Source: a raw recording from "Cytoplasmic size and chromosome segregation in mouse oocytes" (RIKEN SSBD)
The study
The authors halve or double the cytoplasm of mouse oocytes, film them alongside controls through meiosis I, and ask whether cell size affects the acentrosomal spindle, the chromosomes and the timing of anaphase.

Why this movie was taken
It is one of many recordings made to compare oocytes of different cytoplasmic size. Whether this oocyte is halved, doubled or a control was not recorded, nor was its stage at the first frame. Left panel: confocal fluorescence, a maximum projection of 11 planes 4 µm apart, so depth is lost. Green (EGFP) is probably spindle microtubules and magenta (mCherry) probably chromosomes; both are inferred, as the archive names no markers. Right panel: transmitted light, middle plane only, so it need not show the same depth as the left. 200 frames, about 5.03 min apart, 0 to 1000 min; 20 missing frames are black. 0.119 µm per pixel; the field is 53 µm wide, so a cell may not fit entirely. Jumps of the whole field are probably the microscope re-centring on the chromosomes. Images are smoothed, gamma 0.8, with fixed contrast per channel; bleaching is uncorrected. The recording was not chosen for what it shows and may be uneventful.

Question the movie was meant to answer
How do the spindle and chromosomes behave during meiosis I in an oocyte, for comparison between cytoplasmic sizes?

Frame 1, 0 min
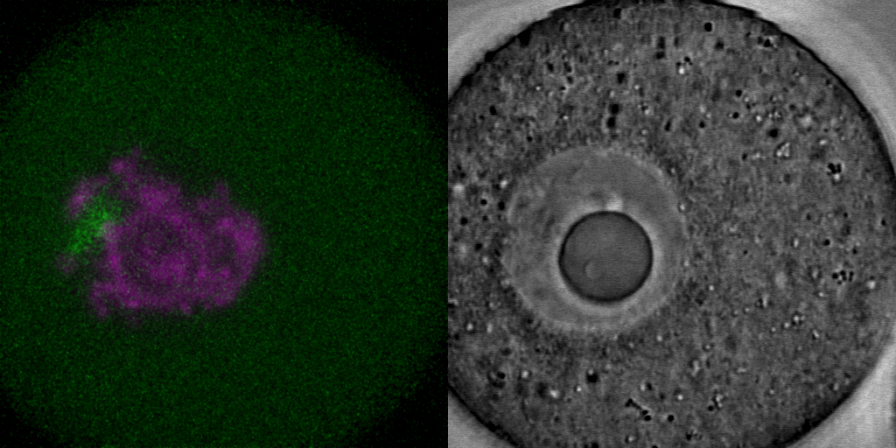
This is a fully grown mouse oocyte still in prophase I: its nucleus, the germinal vesicle, is intact and holds a single large, dense nucleolus. Its homologous chromosomes are paired as bivalents. When Cdk1 becomes active, the nuclear envelope breaks down and the chromosomes condense. Mouse oocytes lack centrioles, so many microtubule-organising centres (MTOCs), together with chromatin-driven nucleation, build a spindle that is sorted into two poles over hours. The bivalents then align, and once the spindle checkpoint is satisfied, APC/C triggers cohesin cleavage, homologue separation and polar body extrusion. The experiment asks whether cytoplasmic volume, which sets the supply of spindle components and dilutes checkpoint signals, alters these steps.

Here the nuclear boundary is still smooth, about 22 µm across and off-centre. The presumed chromosome signal is diffuse, spread through the nucleus and partly ringing the nucleolus, so individual bivalents have not condensed. The presumed microtubule signal fills the cytoplasm evenly, probably largely unpolymerised tubulin or unbound reporter, except for one bright patch beside the chromatin, probably a perinuclear MTOC with its microtubules. No spindle exists yet. The cell measures roughly 57 µm in this plane, smaller than the usual 70–80 µm, which would suit a halved oocyte but cannot prove it.

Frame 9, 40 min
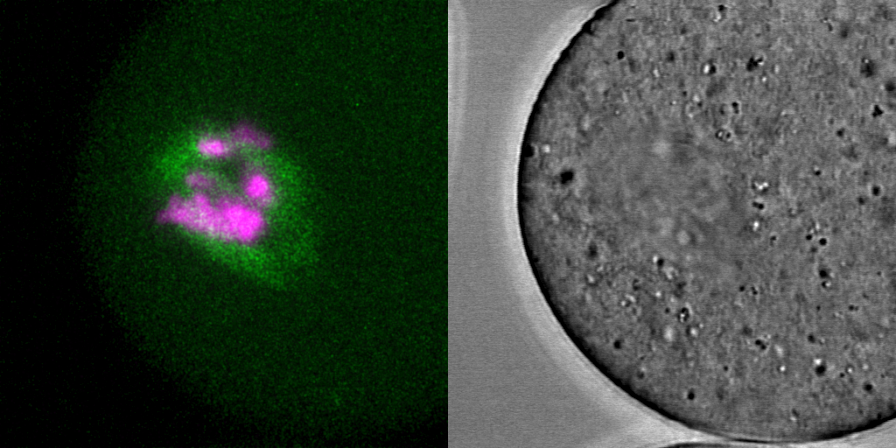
The oocyte has entered meiosis I. Germinal vesicle breakdown falls between 15 and 20 min: at 15 min the nuclear boundary and nucleolus are still distinct, and by 20 min both are gone, leaving a granule-poor patch. So abrupt a loss fits a switch-like rise in Cdk1 activity, which in other work phosphorylates lamins and pore proteins and disassembles the nucleolus. This moment gives the zero point for timing anaphase.

Condensation had already begun inside the intact nucleus, where chromatin sharpened into a perinucleolar ring and separate clumps. Once the nucleolus dissolved, the ring collapsed, and the chromosomes drew together from about 24 to 14 µm across, in bright clumps too crowded to resolve as bivalents.

Microtubules lag behind. The one-sided patch dims around breakdown, recovers by 35 min, and at 40 min polymer flanks the chromosomes on several sides, probably through MTOC fragments plus Ran-GTP-driven nucleation now that cytoplasm reaches chromatin. No poles exist yet.

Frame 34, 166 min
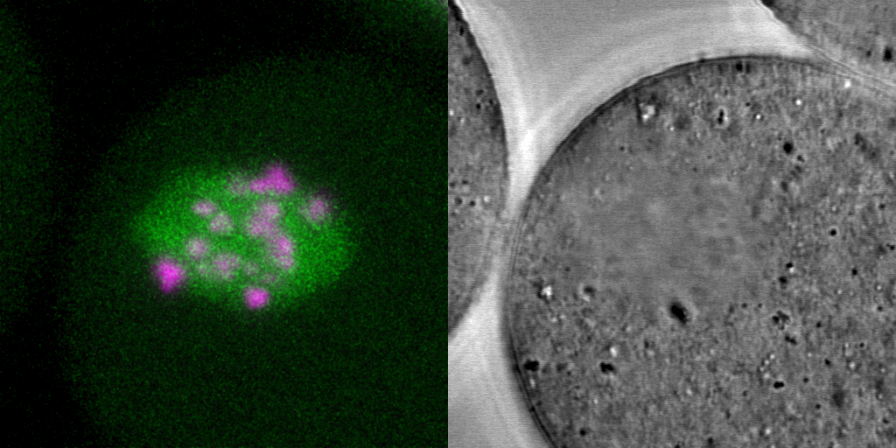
The oocyte builds its acentrosomal spindle in this interval, going from a compact microtubule mass to an elongated one. By 80 min, about an hour after breakdown, microtubules fill the space among the chromosomes, and the clumps have resolved into separate bodies, probably bivalents (fewer than 20 are countable because projection overlaps them). By 126 min they encircle a microtubule core whose centre is nearly chromosome-free. This resembles the prometaphase belt known from other mouse oocytes, in which chromosome arms are pushed outward before stable kinetochore attachment.

Lengthening comes late and fast: the mass is roughly 19 µm across at 146 min but about 26 by 17 µm at 166 min. Kinesin-5 sliding and MTOC sorting probably drive this, although a belt first seen end-on and then tilting would also look longer. The ends remain broad, and the chromosomes are scattered along the spindle with some at its edges, so congression is incomplete and there is no metaphase plate.

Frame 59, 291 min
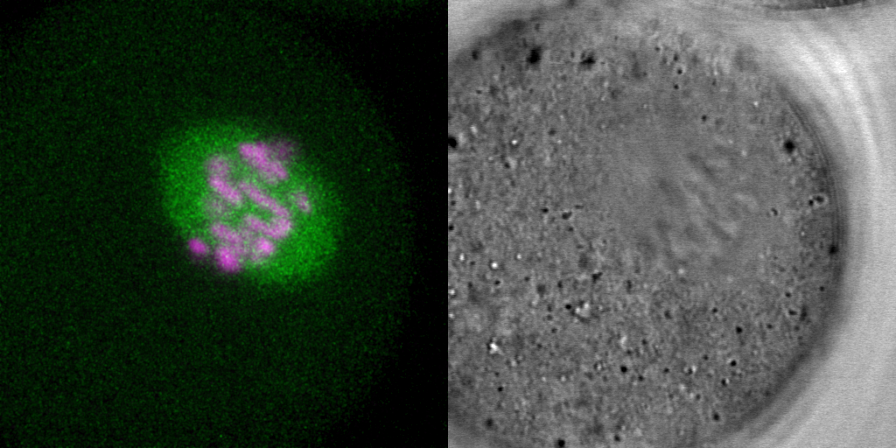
The oocyte biorients and congresses its bivalents, reaching a loose metaphase-like band by about 251 min, nearly 4 h after breakdown. Order comes stepwise: by 186 min many bodies are elongated along the spindle axis, which suggests homologous kinetochores are pulled toward opposite poles. By 206 min most occupy the middle, with one straggler toward one end; at 231 min another body lies toward the opposite end. At 251 and 271 min all sit near the equator, leaving both spindle ends clear, and transmitted light shows parallel rods. Chromokinesins and correction of faulty attachments by Aurora kinases probably drive this.

At 291 min the band looks broader and the spindle shorter and fatter, more likely tilt out of plane than lost alignment. Homologues have not separated, so APC/C is probably still restrained.

The spindle, about 8 µm from one side of the cell at 166 min, now lies roughly 7 µm from the opposite side. Actin-dependent migration may contribute, but the cell rolling could look the same.

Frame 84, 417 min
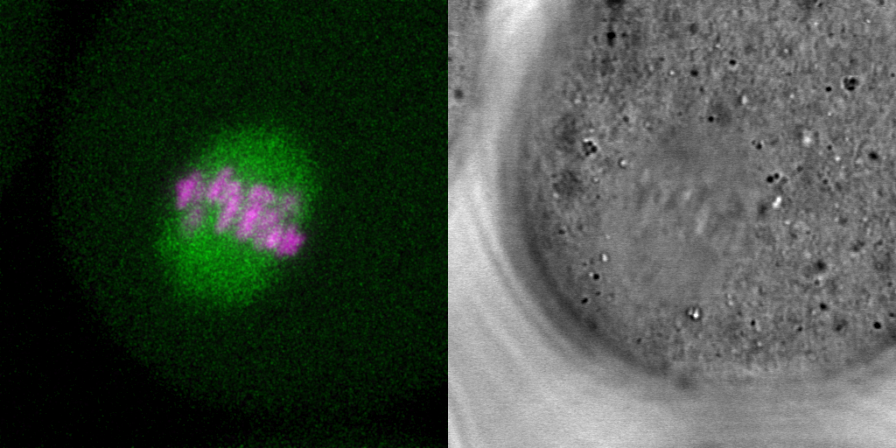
The oocyte holds metaphase I: its bivalents stay on a compact plate and homologues have not separated about 6.5 h after breakdown. At 312 and 332 min the plate narrows to a band about 7 µm thick across a spindle roughly 24 µm long, supporting tilt rather than lost alignment at 291 min. Rods lying along the spindle axis at 377 min suggest bivalents under tension from opposite poles. Single bodies project slightly from the band at 352 and 397 min without travelling to a pole, consistent with oscillation or small attachment corrections. Cohesin probably remains uncleaved, with APC/C either checkpoint-restrained or not yet active enough; no frame shows which.

The spindle axis turns by roughly 50° between 332 and 417 min, and one pole now lies about 7 µm from the cortex, versus roughly 10 µm or more at 332 min. Actin-driven positioning could bring it there before polar body extrusion, but the spindle centre only wanders between about 6 and 11 µm from the cell centre in this plane, the opposite side was equally close at 312 min and granule landmarks shift, so cell rolling may explain much of this. Migration remains unproven.

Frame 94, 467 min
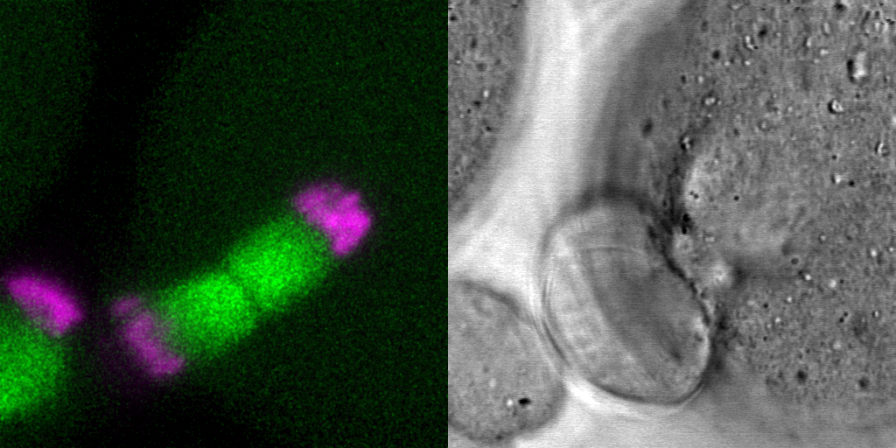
The oocyte leaves metaphase I, segregates its homologues and begins to pinch off its first polar body within about 20 min. The plate is still intact at 447 min, but by 457 min two matching sets lie about 16 µm apart with no visible laggard. Anaphase onset therefore falls roughly 7.1–7.4 h after breakdown, and APC/C has presumably triggered securin and cyclin B1 destruction, freeing separase to cleave arm cohesin. By 467 min the sets are about 27 µm apart, so spindle elongation contributes strongly.

The midzone, wide and dim at 457 min, becomes a brighter bundle about 8 µm wide, probably through ring compression plus stronger MAP binding as Cdk1 activity falls. A central dark gap, where signal at 462–467 min falls roughly 30–40% below its flanks, coincides with the polar body boundary and probably marks dense antiparallel overlap that excludes the reporter. One homologue set lies in the polar body, roughly 25 by 17 µm; the other stays in the oocyte, and the broad midzone shows that cytokinesis is far from complete.

At 457 min the outward set was still roughly 13 µm from the cortex, so final positioning overlapped with anaphase.

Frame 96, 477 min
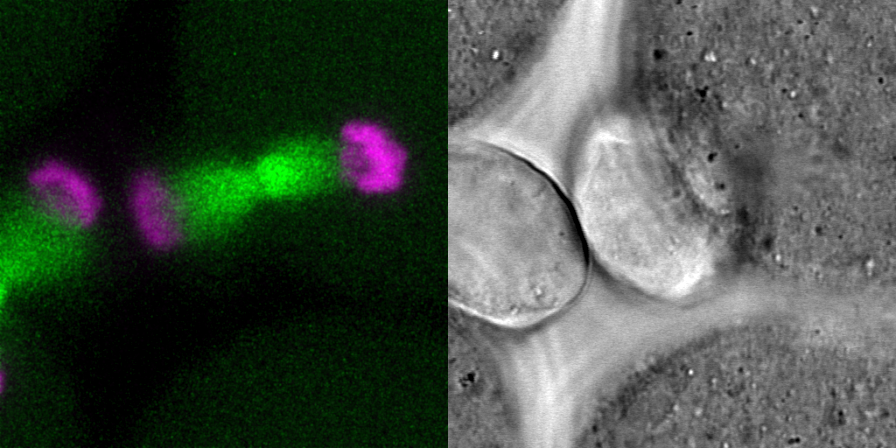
The oocyte moves from anaphase into telophase: spindle elongation has stopped while the cytokinetic ring keeps closing on the midzone. The two homologue sets stay about 27 µm apart, so separation was essentially complete by 467 min. The midzone, however, tapers from a barrel roughly 8 µm wide, notched at the centre, into an hourglass with a waist of about 4 µm. Actomyosin contraction probably squeezes its microtubules into a midbody precursor; abscission is not visible.

The distinct central dark gap is lost by 472 min, so a lasting reporter-excluding overlap is not supported here, although tilt or compaction could hide it. Polymer is now densest on the oocyte side of the waist, perhaps an early, asymmetric midbody.

The retained set curves around the spindle end, still condensed, with no nucleus re-forming. A neighbouring oocyte has also extruded a polar body with attached spindle. It was already in anaphase at 447 min, while the oocyte followed here still held its plate, so the two divide close together but not in step.

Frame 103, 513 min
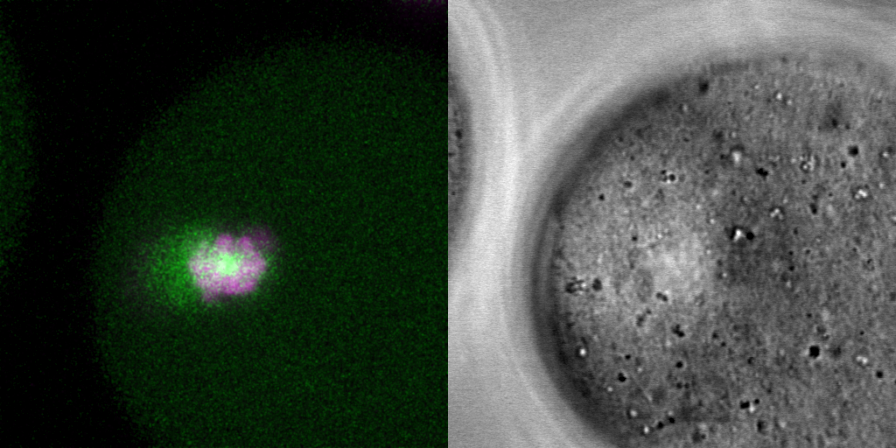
The oocyte stays in late telophase I without an interphase. Its retained chromosomes stay condensed, grouped in a knobbly rosette about 9 µm across, and no nuclear boundary or nucleolus appears. In other work, incomplete cyclin B1 loss, rapid resynthesis and Mos–MAPK signalling keep this transition nucleus-free.

Until 487 min the midzone keeps its waist of roughly 4 µm, brightest there, so abscission is still not visible. The homologue sets appear to draw closer, to about 23 µm at 487 min and only 13 µm at 497 min, while the polar body slides over the oocyte's outline. At 497 min both sets and the midzone between them are still visible, the polar body's set fading as it leaves the imaged depth. The oocyte is therefore rolling and tipping its telophase spindle toward the line of sight, rather than the spindle shrinking back, and the rosette seen nearly end-on from 503 min is its own retained set.

From 503 to 513 min the microtubules on the cortical side dim while signal concentrates inside the rosette. Overlap of the foreshortened midzone with the chromosomes explains this most simply; midzone disassembly or new chromatin-driven nucleation for the second spindle could add to it, and no bipolar meiosis II spindle is visible.

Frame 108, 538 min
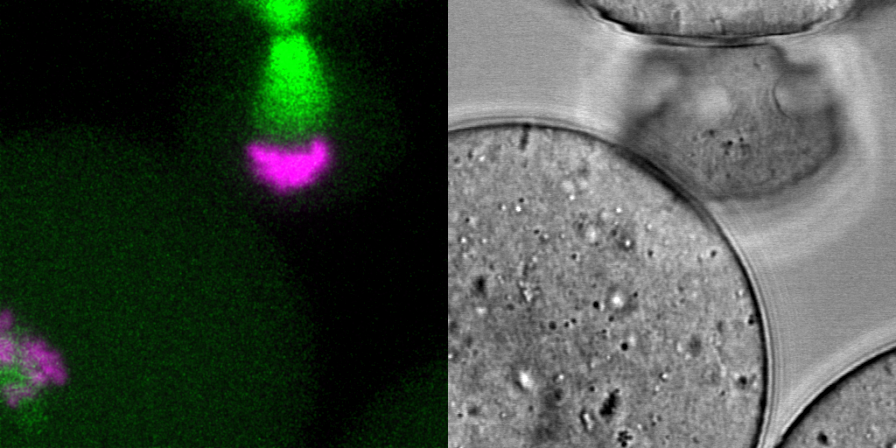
Two oocytes are in view, both between telophase I and meiosis II. The first, followed since nuclear breakdown, keeps its retained homologues as a condensed rosette about 10 µm across, with sparse microtubules beside and within it and neither a nucleus nor a bipolar spindle. Imaging has moved toward a second oocyte: its polar body's chromosomes were already at the edge of view at 513 min, about 39 µm from the rosette, and lie 37 µm from it at 528 min, so the two cells keep their identities.

The second oocyte is in late telophase I, still joined to its polar body by a microtubule bridge. Its midzone stays densest near a waist of a few micrometres at the cell boundary and fades toward the chromosomes, as expected if bundled antiparallel microtubules outlast the rest of the half-spindle. Polymer crosses the waist through 538 min, so abscission is not visible. The polar body, roughly 26 by 18 µm, holds its chromosomes as a condensed crescent, which broadens from about 8 to 10 µm, through either spreading or turning, and no nucleus re-forms.

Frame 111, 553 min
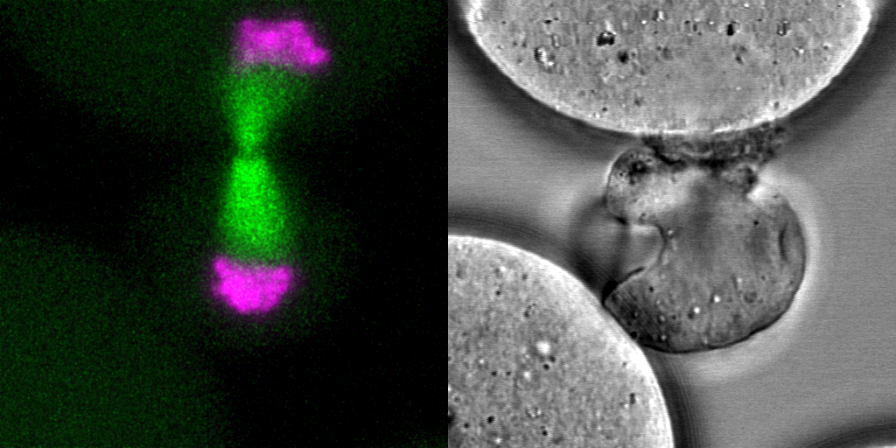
The second oocyte and its polar body hold a late telophase I arrangement, still linked through a constricted midzone. With the oocyte-side homologues now in view, the two sets lie about 29 µm apart, both still condensed, so this bridge joins true partners. The first oocyte, with its rosette, has passed out of view, so this pair gives a later look at the same stage in a different cell.

The waist is about 3 µm and crossed by a thin dim line at 548 and 553 min, where signal falls about a third below its flanks, probably a midbody whose dense antiparallel overlap excludes the reporter. Faint signal continues across it, so abscission is not shown. Polymer is denser on the polar body side and fades toward the oocyte's chromosomes, perhaps because that half-spindle disassembles first, or because of imaging depth.

The polar body is deeply indented and lobed, suggesting cortical contractility, although a focus shift at 548 min exaggerates the change.

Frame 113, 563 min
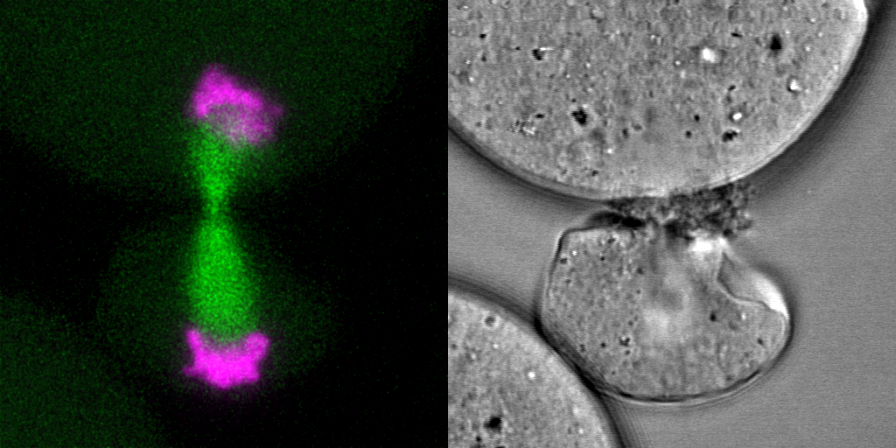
The oocyte and its polar body remain joined in late telophase I, and the midzone is still tightening. Its waist goes from about 3 to 2 µm by 563 min, probably because the ring continues to squeeze the bundle, though slight rotation could contribute. Polymer still crosses the boundary, so abscission is not shown. The dim line across the waist is blurred but persists, its signal still roughly a third below the flanks at 558 and 563 min. A midbody overlap that excludes the reporter remains likely, although a thinner bundle would also dim at its narrowest point.

The homologue sets stay about 29–30 µm apart, condensed and without nuclei. The oocyte's set changes from a bar to an open, tilted ring with microtubules reaching its hollow; the polar body's set forms a cup with horns toward the midzone. Turning or loosening around the half-spindle end could explain both, and no second spindle is visible.

The polar body's deep indentation opens out by 558 min, and another lies on the opposite side at 563 min. Shifting cortical contractility probably causes this, but rolling or focus could contribute.

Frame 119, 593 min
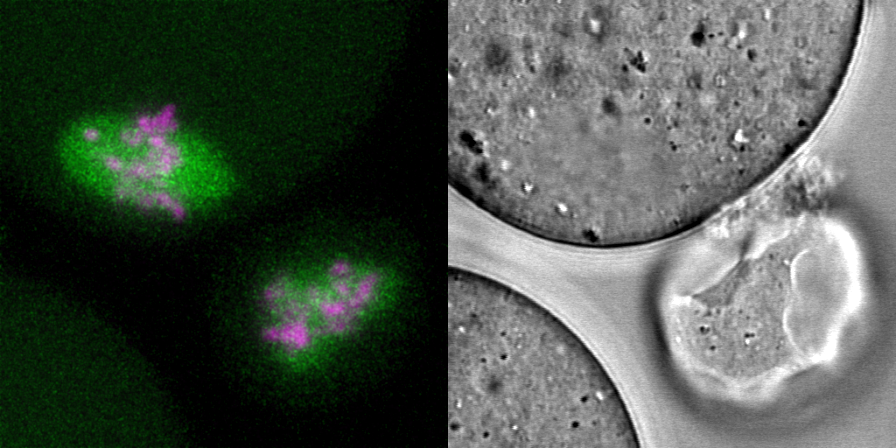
The oocyte completes its passage from telophase I into meiosis II and builds a second spindle without forming a nucleus. The midzone thins to a faint thread by 573 min and no bridge is detectable at 578 min; abscission is likely, though the membrane itself is not resolved.

As the old half-spindles disperse, both condensed homologue sets open into separate bodies, probably dyads whose sisters are still joined by centromeric cohesin. Polymer that lay only on the midzone side then surrounds the oocyte's chromosomes by 583–588 min. By 593 min it forms a two-ended spindle about 21 by 11 µm, with most chromosomes loosely across its middle and one near an end. Returning Cdk1 activity, with MTOCs and assembly factors already active, probably explains why this takes about 20 min, versus hours in meiosis I.

The polar body's chromosomes also scatter among weaker microtubules without clear poles, so its cytoplasm probably shares the M-phase return. Its folded surface still suggests cortical contractility.

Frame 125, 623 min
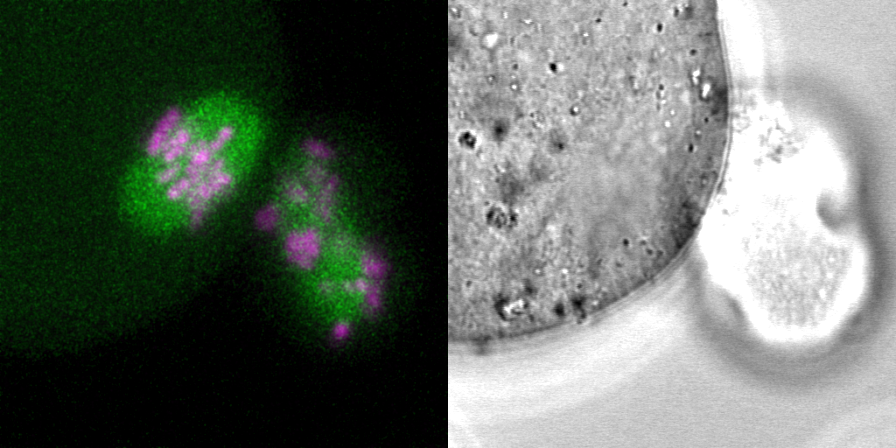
The oocyte finishes congressing its chromosomes and forms a metaphase II plate, about 35 min after the bridge became undetectable, whereas meiosis I took hours to reach one. At 598 and 603 min single bodies still lie toward the spindle ends. By 613 min all have gathered into a band about 6 µm across a spindle roughly 23 µm long. At 623 min the band loosens into rods parallel to the spindle axis, probably dyads under tension, though tilt could broaden it. No sister sets separate; in other work Emi2 restrains APC/C here until fertilisation.

The spindle axis turns by about 70° but stays roughly parallel to the nearby cortex, which turns with the attached polar body. Rolling therefore probably explains most of the rotation.

The polar body's chromosomes instead disperse from about 14 to 22 µm along a strand of microtubules, forming separate clumps without a plate. Its cytoplasm evidently supports polymer, but probably lacks enough organised poles or stable attachments to align them. Its deeply folded surface keeps reshaping.

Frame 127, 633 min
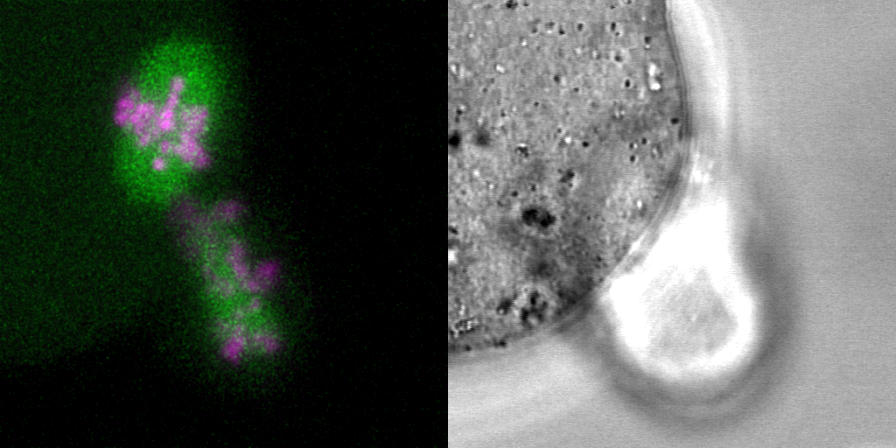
The oocyte holds metaphase II: its chromosomes stay within one spindle and no sister sets separate. At 628 min they spread along roughly 13 µm of a shorter-looking spindle, but by 633 min they regather near the middle, with one rod reaching toward a pole. Anaphase would not reverse like this, so tilt is the likelier cause and probably also explains much of the loosening at 623 min; small oscillations could contribute. Emi2 presumably keeps APC/C restrained.

The spindle turns by a further 30° or so as the polar body slides around the oocyte's outline, yet still lies along the nearby cortex, which again favours rolling of the whole cell.

The polar body's chromosomes remain scattered clumps along a microtubule strand, still without a plate. The strand shortens from about 22 to 18 µm, and its dim upper clumps now project over the oocyte's edge, so tilt may account for this. The body's outline becomes teardrop-shaped and its deep fold disappears, through either cortical relaxation or a change of view.

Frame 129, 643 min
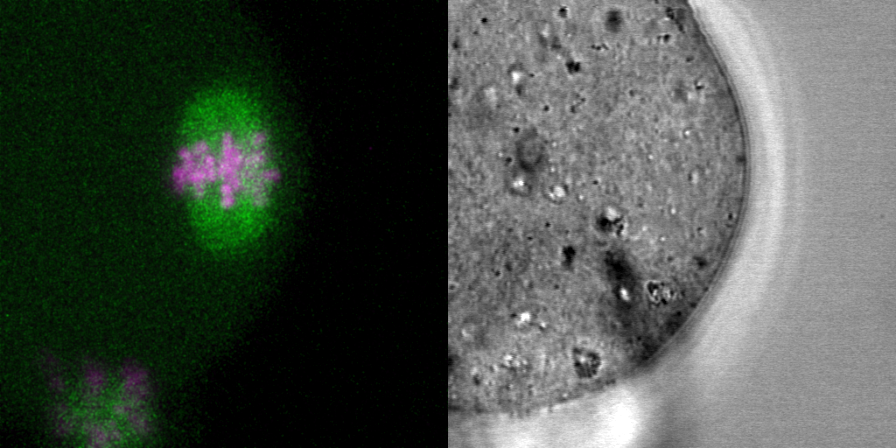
The oocyte stays in metaphase II, and its chromosomes return to a clear plate. At 638 min they form a ragged equatorial band with one rod pointing toward a pole. By 643 min they span about 13 µm across the spindle's middle and both spindle ends are clear, although a central group still extends about 9 µm along the axis. The spindle is about 20 µm long again. This supports tilt as the main cause of the spread at 628 min, and with no sister sets separating, the arrest presumably holds.

The polar body's chromosomes move away from the spindle, from about 22 to at least 30 µm between centres, while the spindle axis turns only slightly and stays alongside the cortex. Rigid rolling within the image plane cannot explain that, so my 633 min reading was too simple. Out-of-plane rolling is likely, given the new granule landmarks and the dimmer polar body, but the detached body may also slide over the oocyte, or the spindle drift beneath its cortex.

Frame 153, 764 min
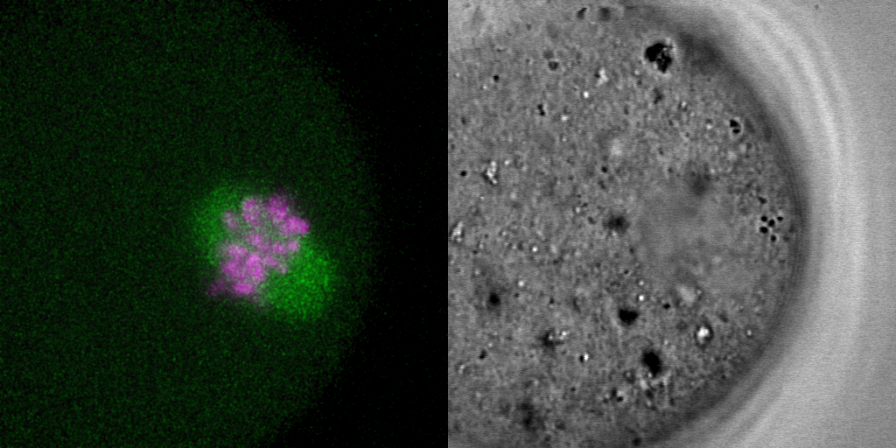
The oocyte stays in metaphase II, about 2.5 h after its plate formed, with no sister sets separating and no second polar body in view. Its alignment is not perfect, however. At 648 and 653 min small bodies lie 5–7 µm from the plate in both spindle halves, and from 668 to 678 min one lies 6–8 µm toward one pole. Between them, at 663 min, nearly all the chromosomes form a tight band about 5–6 µm thick across a spindle roughly 22 µm long, so single chromosomes, or single chromatids, probably leave the plate while the rest hold. With the plate intact this is not anaphase, and presumably Emi2 still holds APC/C in check.

From about 690 min the spindle tips step by step toward the line of sight, and by 724 min separate bodies, probably dyads, make a rosette about 12 µm across, matching the plate's width. By 764 min polymer again projects from two opposite sides, as expected if the spindle tilts back. One body protrudes at 744 min and is regrouped by 764 min, through small oscillation or perspective.

The polar body leaves the view by 653 min, probably as the oocyte rolls, but the spindle is followed throughout, so this is the oocyte that lost its bridge at 578 min. A granule-poor patch matches the spindle region, probably because its microtubules exclude organelles.

